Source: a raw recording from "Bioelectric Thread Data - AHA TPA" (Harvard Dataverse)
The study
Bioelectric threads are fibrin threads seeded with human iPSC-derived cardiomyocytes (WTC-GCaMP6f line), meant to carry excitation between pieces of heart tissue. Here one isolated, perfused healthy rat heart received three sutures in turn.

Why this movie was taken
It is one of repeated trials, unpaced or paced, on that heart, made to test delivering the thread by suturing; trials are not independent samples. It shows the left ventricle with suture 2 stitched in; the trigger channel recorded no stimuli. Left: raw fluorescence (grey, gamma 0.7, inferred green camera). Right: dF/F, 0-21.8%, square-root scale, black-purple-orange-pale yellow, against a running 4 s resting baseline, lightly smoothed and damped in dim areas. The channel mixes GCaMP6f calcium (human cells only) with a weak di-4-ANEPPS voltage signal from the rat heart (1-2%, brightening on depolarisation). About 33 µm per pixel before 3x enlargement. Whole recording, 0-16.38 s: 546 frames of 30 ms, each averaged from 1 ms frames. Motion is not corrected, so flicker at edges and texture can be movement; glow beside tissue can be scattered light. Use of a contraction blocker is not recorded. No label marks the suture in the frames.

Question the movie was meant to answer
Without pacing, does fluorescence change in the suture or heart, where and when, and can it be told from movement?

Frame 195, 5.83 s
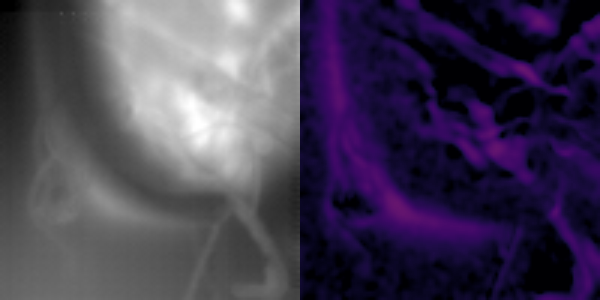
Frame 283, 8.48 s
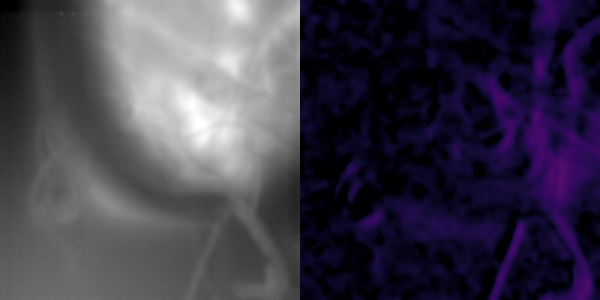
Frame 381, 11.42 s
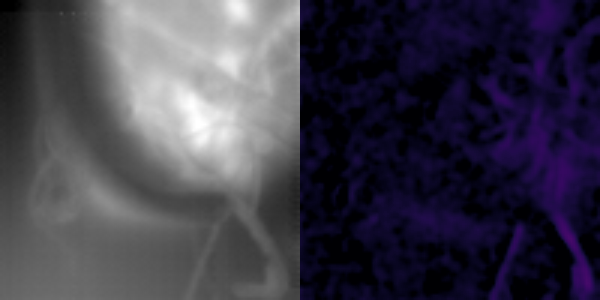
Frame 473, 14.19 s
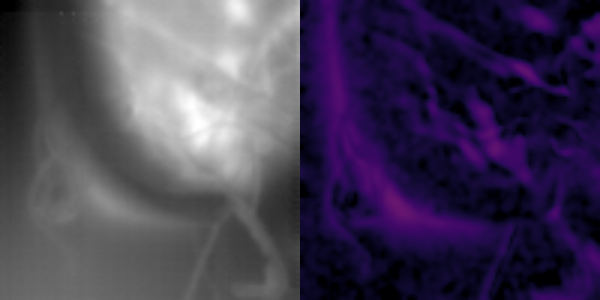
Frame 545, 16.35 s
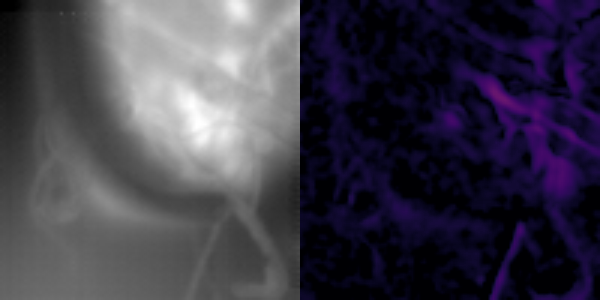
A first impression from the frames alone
The stitched segment activates at or just after a ventricular beat, so it may have a separate trigger from the free thread. The notes put the graft onset at about 12.64 s in the free strand near the heart, a ventricular depolarisation at 12.74 s, and the stitched segment's rise at 12.75-12.85 s with a later peak (about 13.05 against 12.9 s). At 13.07 s the stitched segment and hooked strand are both bright, with a dimmer gap between them at the margin. The usual reading is one wave travelling from the free strand into the stitch. But the segment in closest contact with rat muscle rises within about 0-0.1 s of the muscle's own upstroke, so local host excitation, or host excitation of tissue already primed, cannot be excluded. It also means the rat muscle was probably becoming refractory as the stitched part fired, so failure of the stitch to capture the heart is weaker evidence of no coupling. Against host triggering, neighbouring ventricular beats brought no graft response. Delayed buried-tissue kinetics are another explanation.

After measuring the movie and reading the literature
Stitched graft follows its own thread, not the heartbeat
In one movie the buried part of a human heart-cell thread lit up just as the rat heart beat, but in a second event it followed the free part of the thread by the same 85 milliseconds at a different moment of the heart's cycle, so the beat was probably a coincidence.

A fibrin thread of human heart cells was stitched into a rat ventricle, part buried and part hanging free. The first reader saw the buried part light up as the ventricle beat and asked whether rat muscle had triggered it.

Two tests cannot be run. The thread is too dim at the heart margin to trace a wave across it, and the 1 ms frames are not available. One event also speaks against reliable conduction: in 017 the free strand fired first and the stitch stayed silent. So free-first following was seen in 2 of 3 free-led events.

The coincidence is real. In 013 the free strand starts at about 12.63 s, the ventricle depolarises at 12.70 s, and the stitch centre reaches 10% of its rise about 10 ms later.

The ventricular trigger fails the comparison the reader asked for. In 014 the stitch began 0.69 of a cycle after a beat, against 0.06 in 013, yet it followed the free strand by the same delay: 84-86 ms against 78-85 ms in raw traces. Delays to the far end and hook matched too. The near end of the stitch lit before the 013 beat, and a strand-only event in 017 shows scattered light is too weak to explain that. Across five movies, 0 of 182 other beats were followed by a stitch transient, and nine stitch onsets show no clustering in the ventricular cycle (p 0.70), although three fall near a beat where 1.8 are expected. Averaging to 30 ms shifts the measured delay by no more than about 2 ms in a rebinning test.

The best account, at about 0.85, is a graft wave that starts in the free strand and enters the stitch. What is seen is order and delay; conduction as the cause is inferred.

The refractoriness argument applies to 013 alone. Other stitch transients began at 0.23-0.74 of the cycle, and none of the nine visibly shortened or lengthened the ventricular interval. That suggests absent or ineffective capture; weak coupling is not excluded.

The reader was partly right that the stitch can have its own trigger. It led clearly in 4 of 9 transients, weakly in 2, and fired alone in 1. Outward delays repeat within 017 and within 011 but not within 016, so outward conduction is plausible and independent firing not excluded. No evidence ties that trigger to the ventricle.

The record says only that the thread remains 'functionally conductive'. The nearest paper, PMC12477673, tests graft phase in acutely implanted tissue and finds intermittent entrainment; PMC4498815 reports uncoupled patches. What is added is a within-suture timing comparison. All of it comes from one suture in one heart.

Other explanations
1. Ventricular beat triggers the stitch in 013: about 0.05. For: about 10-20 ms coincidence; 3 of 9 stitch onsets fall within a tenth of a cycle of a beat (1.8 expected). Against: same delay in 014 far from a beat; 0 of 182 other beats followed; near end lights before the upstroke.
2. Beat plus tissue primed by the free thread: about 0.05. Predicts a shorter delay in 013 than 014; the difference is at most about 6 ms at the 10% level (raw), 0-4 ms otherwise. A small contribution cannot be excluded.
3. Independent free and stitched pacemakers: about 0.04 for 013. For: the stitch starts first in 6 of 9 transients and alone in 1; the free strand fires alone in 1; the two weak 016 pairs have unequal delays (about 120 and 185 ms), so conduction is not shown there. Against: matched delays in 013 and 014, and near-equal pairs within 017 (about 146-153 ms) and 011 (about 245-268 ms), among transients seconds apart.
4. Movement or scattered light: about 0.01. Beat wobble is under 1%; scatter control above.
5. Slow buried-tissue kinetics: present (slower rise, far-end delay grows from the 10% to the 50% level), but would not align onset with a beat and is the same in 014.

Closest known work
Nearest: PMC12477673 (opened by passages). Mini human engineered tissues acutely implanted in perfused rabbit hearts; graft-to-QRS delay tested with circular statistics; intermittent entrainment (about 89 ms delay, 2:1-4:1) alternating with independent drift. Same: acute graft, ex vivo heart, phase question. Differs: no thread with a free end as an alternative trigger. Left as new: the timing comparison of free and stitched segments of one suture, in one heart.
PMC4498815 (opened by passages): GCaMP3 human patches on rat epicardium, 6 of 6 detected uncoupled and slowly self-beating at 4 weeks; detected intramyocardial grafts coupled. Differs: 4 weeks, not acute suturing.
PMC6004416 (opened by passages): human cardiomyocytes on fibrin microthreads conduct at 3.7-24 cm/s in vitro. Differs: not in a heart; faster than the apparent speed here.
PMC10528042, PMC13382989: search results only, not opened.

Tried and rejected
- Raw against beat-subtracted timing: agree within about 4 ms, so subtraction did not create the result.
- 30 ms averaging: rebinning an interpolated 014 upstroke at 30 bin phases moved the delay by at most 2.4 ms (83.2-85.6 at 10%, 85.0-86.5 at 50%). This cannot recover detail the averaging removed.
- Ventricular reset: intervals containing or following all 9 stitch onsets lay within the range of the other intervals.
- Fixed regions for 016/017 replaced by movie-specific ones because the field shifted. Margin timing abandoned: crossings are in noise.
- Stimulus locking in 014 and 017: onsets at about 13.3 s, and 0.7, 11.4, 15.7 s, share no fixed lag from the 2 s pulses; the first 017 event is about 0.13 s after a pulse and may be paced.
- Not run: uniform-speed map across the margin (gap dark), 1 ms frames, movie 015.

